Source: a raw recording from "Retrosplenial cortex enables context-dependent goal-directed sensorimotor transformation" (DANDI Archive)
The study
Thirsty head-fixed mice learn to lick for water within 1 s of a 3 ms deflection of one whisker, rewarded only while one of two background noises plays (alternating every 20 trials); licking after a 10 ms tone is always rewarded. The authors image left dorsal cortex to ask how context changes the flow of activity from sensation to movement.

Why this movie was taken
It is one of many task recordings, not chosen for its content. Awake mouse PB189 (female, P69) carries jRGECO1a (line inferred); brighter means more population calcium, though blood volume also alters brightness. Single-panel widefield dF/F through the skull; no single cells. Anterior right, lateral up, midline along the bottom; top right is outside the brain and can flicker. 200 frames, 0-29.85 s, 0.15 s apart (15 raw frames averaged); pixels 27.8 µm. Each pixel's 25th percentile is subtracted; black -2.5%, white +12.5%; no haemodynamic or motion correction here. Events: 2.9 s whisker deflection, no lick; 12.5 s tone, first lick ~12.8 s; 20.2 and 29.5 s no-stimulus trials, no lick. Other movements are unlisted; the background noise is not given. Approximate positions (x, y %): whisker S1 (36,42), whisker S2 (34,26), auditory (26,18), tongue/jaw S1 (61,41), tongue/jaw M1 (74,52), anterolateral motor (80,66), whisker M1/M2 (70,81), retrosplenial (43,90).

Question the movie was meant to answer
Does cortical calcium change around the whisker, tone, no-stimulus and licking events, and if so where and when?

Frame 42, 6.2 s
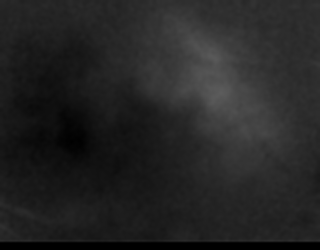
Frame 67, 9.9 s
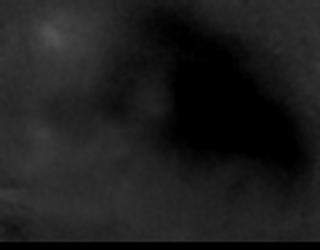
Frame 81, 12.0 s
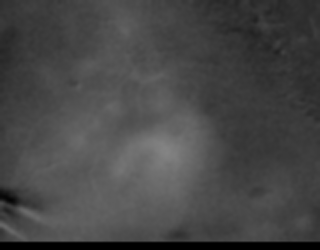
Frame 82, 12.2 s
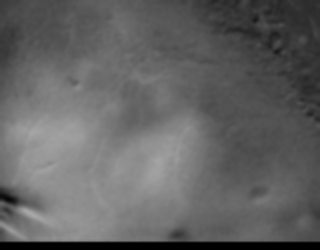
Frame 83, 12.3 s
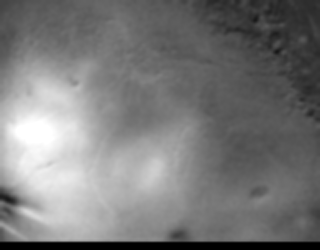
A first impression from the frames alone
Tongue/jaw cortex switches off as a sharply bordered block while neighbouring snout/whisker S1 is active. Seen: at 9.3 and 9.9 s the whole tongue/jaw band falls to the display floor with a steep posterior border; at 9.3 s a patch just behind that border is active. The same arrangement returns at 20.4 s (low band beside a whisker/snout patch that becomes a snout burst by 20.7 s) and at 25.5 s (low band beside a small active spot). The pauses last about 0.15-0.5 s, follow no whisker cue, and at least two rebound into bursts. Known: cue-locked tongue/jaw suppression occurs in a delayed-lick task (PMC8285666). Inference: the motif called cue-evoked suppression may also exist as a spontaneous local down-state or a push-pull between jaw and snout territories. Clipping at the floor hides the true depth.

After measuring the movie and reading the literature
Mouth cortex flickers as one block
In a 30-second clip from one awake mouse, the cortex areas for tongue and jaw repeatedly dimmed together for a fraction of a second, and the patch next to them usually dimmed too instead of switching on.

Untested first. There is no blood-volume reference, mouth video, spike recording or unclipped depth here, so cause and mechanism stay open.

What is seen. At 9.15-9.9 s the tongue/jaw territory of sensory and motor cortex dims as one piece, while an adjoining patch lights up at 9.45 and 9.75 s. A similar arrangement appears at 20.4 s and weakly at 25.5 s. The picture is only partly as described: the patch is itself low in two of the three clipped frames, and the edge is a slope 0.8-1.5 mm wide.

What it is not. The proposed push-pull fails as a rule. The patch was above its own baseline at 0 of 21 block troughs, and at 4 of 20 after the rest of cortex was subtracted. Repeating this with atlas positions and leaving out the featured episode gave 0 of 19 and 3 of 20, and no pixel rose reliably at troughs. Whisker cortex proper, further away, is unrelated, so co-dimming applies to the adjoining patch, where scattered light may contribute. Not every movie agrees strongly: PB187 has only three relative troughs and shows no relation, and a lowest-frame test in a second movie of this mouse was not significant. A discrete silent state is not favoured either: rapid drops and rises are equally frequent (15 and 16), skew is small, and there is no mean rebound. Two of 22 troughs follow a listed event, against 1.5 by chance.

What it probably is. Tongue/jaw S1 and M1 fluctuate together as one unit, and the patch forms a partly separate unit that occasionally diverges in either direction. Neural origin is inferred. The tdTomato movie weighs against certainty: four troughs of at least 1%, with the patch dimming in all four, high S1-M1 correlation and one 3.1% step. It has no 1% trough once the rest of cortex is subtracted, while the five calcium movies have 3-20. Fast repeated drops set this movie apart (15 against 1) but not every other calcium movie, which have 0-5. That is one control animal.

What processing could do. Averaging to 0.15 s and clipping limit timing and depth but do not create a block; drawing the block from dip frames was circular until repeated with atlas positions.

What is known. The source paper analyses spontaneous correlations among these same areas; cue-locked tongue/jaw suppression is published with spikes; local spontaneous events in awake cortex are established. What remains is single troughs in one clip, an instance of a known kind.

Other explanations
1. Push-pull between mouth and snout territories as a rule: about 4%. For: 9.45, 9.75 and 20.7 s; opposed frames block-low/patch-high 1 here, 2 in rec_16214111, and block-high/patch-low 1 there and 2 in rec_16214136; PB187 patch +0.07% at 3 relative troughs, 2 of 3 up, whisker S1 up in 3 of 3 (p 0.03, uncorrected). Against: both-low frames 20 here, and the tests above. Scatter between neighbours could hide a weak opposition.
2. Local sleep-like OFF state: about 10%. For: brief, regional, block-wide; 21 troughs vs 14 peaks in the raw trace. Against: fast drops (15) and rises (16) are equally common, skew -0.08 to -0.2, no mean rebound. Untested: spikes, LFP, arousal.
3. Spontaneous version of cue-evoked lick suppression: about 5%. Same territory, but 2 of 22 troughs follow an event (1.5 by chance). The whisker trial troughs at 3.15 s, one case. No video.
4. Blood, movement or stray light as the main cause: about 15%. For: no haemodynamic correction; the tdTomato movie has 4 troughs of at least 1%, with the patch dimming in 4 of 4, a -3.14% one-frame step, and high S1-M1 correlation. Texture rises to the 88th percentile at frame 137 (20.4 s), when edge streaks are visible. Against: after subtracting the rest tdTomato has no 1% trough; one-frame drops beyond 1.5% number 15 here and 1 there; texture at frames 60-67 is in the lowest 10%. Other calcium movies have only 0-5 such drops (PB174 none), so speed alone does not separate every calcium movie from tdTomato. One control animal.
5. Display: 'switched off' exaggerates a level at least 2.5% below the pixel's 25th percentile.

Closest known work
Nearest: PMC13313688 (opened, passages and the Figure 4 section). Same dataset; spontaneous pre-stimulus correlation among tjM1, tjS1, ALM and whisker areas. Differs: averaged correlation, no single troughs. Left as new: only that single, roughly one-frame troughs can be seen, with the adjacent patch usually low too.
PMC8285666 (opened, passages): in a delayed-lick task expert mice suppress tongue/jaw cortex 160-210 ms after the whisker cue in calcium, with firing reduced too, and a tdTomato control. Same territory; cue-locked, averaged and tied to withheld licking.
PMC10015011 (opened, passages): awake voltage imaging, more local wave events in wakefulness, most power at 1-4 Hz. Same general kind; no tongue/jaw block in the passages read.
PMC5328594 (opened, passages): spontaneous mesoscale motifs in awake and anaesthetised mice, related to intracortical connections; mouth and nose S1 are labelled areas. Spike-triggered method differs.
PMC6342525 (opened, passages): thalamic reticular control of local NREM sleep; a different state.
PMC5444901, PMC12632314 (search openings only, not opened): up/down states, and induced ON/OFF periods in awake mice.

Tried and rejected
- Neighbour rises when the mouth block drops: rejected by event averages against circular shifts, opposed/matching frame counts, the lowest 10% of frames and atlas discs with the episode excluded. Weaker cases: lowest-10% test not significant in rec_16214111 (-0.29 sd); PB187 relative troughs show no relation. The measure can find opposition: it flags 1 frame here, 3 in rec_16214111 and 2 in rec_16214136.
- Rise elsewhere at troughs: none (max-statistic p 0.87).
- Rebound as a rule: rejected.
- Only mouth cortex does this: rejected; 22 troughs in the block, 16 in the patch, 7 each in two other areas, 1 each in two more.
- Knife-edge border: rejected.
- Synchrony as proof of calcium: rejected, tdTomato shows it too.
- Could processing make it? Averaging 15 frames hides rhythms above 3.3 Hz and may alias them, and it can split or shorten troughs; 0.8-pixel smoothing is too small for the border width. Percentile subtraction fixes only the zero level and clipping flattens the depth; neither creates the timing. Picking one 30 s excerpt limits any rate estimate. My 21-frame median high-pass removes slower events, and choosing the block from dip frames was circular until redone in a check. Regressing or subtracting the rest of cortex can bias relations towards opposition, yet opposition was still not found.

